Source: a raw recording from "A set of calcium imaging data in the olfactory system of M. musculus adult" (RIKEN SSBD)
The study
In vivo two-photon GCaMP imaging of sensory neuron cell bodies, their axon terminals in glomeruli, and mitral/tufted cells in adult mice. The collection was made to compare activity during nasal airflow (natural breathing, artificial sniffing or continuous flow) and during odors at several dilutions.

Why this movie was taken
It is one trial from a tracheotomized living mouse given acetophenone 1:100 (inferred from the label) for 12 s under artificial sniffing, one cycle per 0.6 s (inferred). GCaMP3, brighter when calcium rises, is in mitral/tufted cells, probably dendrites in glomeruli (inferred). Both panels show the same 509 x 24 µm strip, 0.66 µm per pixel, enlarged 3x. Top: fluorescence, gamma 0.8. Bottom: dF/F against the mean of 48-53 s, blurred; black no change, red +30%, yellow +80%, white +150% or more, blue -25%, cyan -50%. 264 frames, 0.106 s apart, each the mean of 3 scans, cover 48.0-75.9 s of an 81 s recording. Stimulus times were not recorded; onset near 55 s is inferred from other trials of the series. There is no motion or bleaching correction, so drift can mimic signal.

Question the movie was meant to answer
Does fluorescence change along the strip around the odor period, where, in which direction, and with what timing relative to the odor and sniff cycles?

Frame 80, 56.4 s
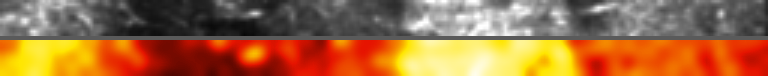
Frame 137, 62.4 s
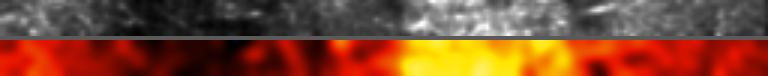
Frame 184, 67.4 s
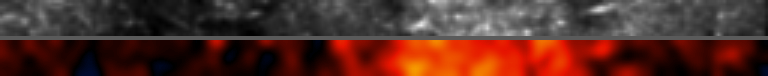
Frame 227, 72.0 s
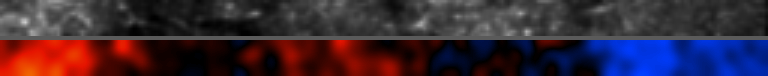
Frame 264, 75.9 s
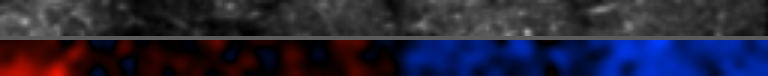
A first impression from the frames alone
Near-end tufts pulse as strongly after the odor as during its last sniffs. Seen: near-end peaks were about 33% at 67.0-67.1 s. After the brightest glomerulus lost its odor pulse, near-end peaks reached about 35-38% and were still there at 74-75.9 s, with troughs near 5-8%. Before odor the swing was about 5-10% either side of the mean. Removing the odor therefore barely changed the near-end pulse. Inference: by late odor the specific odor drive may have adapted away, leaving airflow input with a raised gain that outlasts the stimulus. That could come from sensitized sensory neurons, loss of presynaptic inhibition, or potentiated tufts. Residual odor fits less well, because the most odor-sensitive glomerulus shows no extra drive and the pulse does not decline over several seconds. A selective local residue remains possible.

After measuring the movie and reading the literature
One glomerulus keeps its strong pulse after odor ends
In a mouse olfactory bulb, one patch kept pulsing with every artificial sniff as strongly after a 12-second odor as at its end, in 4 of 4 trials of one field, and whether lingering odor or a louder response to plain air causes it is untested.

The observation holds; its cause cannot be tested here. No odor trace, air-only trial, sniff pause or sensory-axon recording is available.

Seen: in trial 9 the left-end glomerulus swings by 17.5% of resting fluorescence per sniff before odor, 27.7% in the last odor sniffs and 30.1% from 68.5 to 75 s, without decline. Trials 6, 8 and 10 agree, so 4 of 4 trials, but one glomerulus in one field. Over the same frames the brightest glomerulus falls from 45% to 10-13%, at or below its air pulse, and the right-end glomeruli fall below baseline and almost stop pulsing. Movement at the left end is at most 0.15 display pixels. Frame averaging, blur and the shared baseline act equally on all windows, and the gray panel shows the same growth.

The first reader proposed an airflow response at raised gain. Two measurements speak against it as the whole story. The middle tufts had almost no air pulse, in roughly opposite phase, yet after odor pulse at 9-19%, near the odor phase, fading over about 5 s in 4 of 4 trials. And the left-end pulse moves 15-25 degrees (25-40 ms) earlier relative to its neighbours in 4 of 4 trials. The reader's "most odor-sensitive glomerulus" argument is also weak: the middle tufts respond 49-93 ms before the brightest in 4 of 4 trials.

Several results limit my own reading, that odor-type drive outlasts the stimulus. The left end's absolute phase shift depends on the assumed sniff rate, from 21 to 62 degrees, and at the low value it is only about halfway to the odor phase. The left end is not early at odor onset, so high affinity is not shown for it. It stays flat for 8 s, and the middle pulse dips and regrows; neither fits simple washout. In trial 10 the post-odor pulse map resembles the air map more than the odor map. Pulse shape is unchanged.

On balance I favour lingering odor or slow sensory shut-off, added to the air pulse, at about 50%; raised airflow gain about 25%; release from inhibition about 18%. The nearest opened paper attributes small post-odor transients under artificial inhalation to incomplete odor clearance (PMC6597857); persistence after odor is known by title as an afterimage (Patterson 2013). What remains new is the size, duration and local restriction. The likely source paper could not be opened, and a later summary covers odor-shifted phase, not persistence.

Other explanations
1. Raised gain for airflow, the reader's choice: about 25%. For: no decay in L; presumed clean air; unchanged pulse shape; small phase shift. Against: M had no air pulse to amplify; Br and R air pulses are not raised; L's phase does move against both neighbours. A larger response could itself peak earlier: single-sniff amplitude and phase correlate inconsistently (r -0.61 to +0.77, 8 windows of 10 overlapping sniffs), so this is not excluded.
2. Circuit rebound or disinhibition of L and M while Br and R are suppressed: about 18%. For: opposite signs in neighbours; M's dip then regrowth. Against: L's pulse does not fade as R recovers (swing 2 to 8, mean -22 to -13).
3. GCaMP3 nonlinearity on a raised baseline as the whole cause: about 6%. For: L's mean is +23%. Against: phase shift relative to neighbours; M pulses at 9-14% late on while its mean is only +6 to +9%.
4. Drift, bleaching or display artefact: <1%.

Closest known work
Nearest opened: PMC6597857, artificial inhalation with two-photon calcium imaging of mitral/tufted cells. It notes small transients just after odor that "likely reflect incomplete clearance of odorants". Same: sniff-locked post-odor signals. Differs: slow sniffs (0.25 Hz), small and brief. Left as new: a full-size pulse lasting 8 s in one glomerulus while neighbours are suppressed.
PMC3761593 (not open; title seen in the references of PMC8369031, opened): Patterson et al. 2013, odor representations "persist as an odor afterimage". Same general kind by title; details unchecked.
PMC12506969 (opened): airflow sensing in the bulb, and summary of Iwata 2017 on phase; no post-odor pulse in the passages read.
PMC4585128 (opened), PMC5951802 (opened): mitral/tufted glomerular responses habituate during or after 30 s odor; no post-odor pulse per sniff in the passages read.
PMC3610170 (opened): apparent offset responses in awake mice come from sniff bursts. Not the case here; the pulse rate stays near 1.66-1.67 Hz.
PMC5890244 (opened): M72 mitral/tufted output; search terms found nothing post-odor.

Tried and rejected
Lateral drift or bleaching. Change of sniff rate. My first reading that L keeps a largely odor-like phase: narrowed, because the own-phase shift depends on the assumed sniff rate; only the 15-25 deg shift relative to neighbours is kept. Spatial pulse maps do not separate the hypotheses: pre-odor, odor and post-odor maps all resemble the texture, and trial 10 goes the other way. Pulse shape did not separate them. Amplitude-phase correlation was inconsistent. Not testable here: odor concentration, air-only trials, sniff pause, sensory axons, other animals, M72 identity.

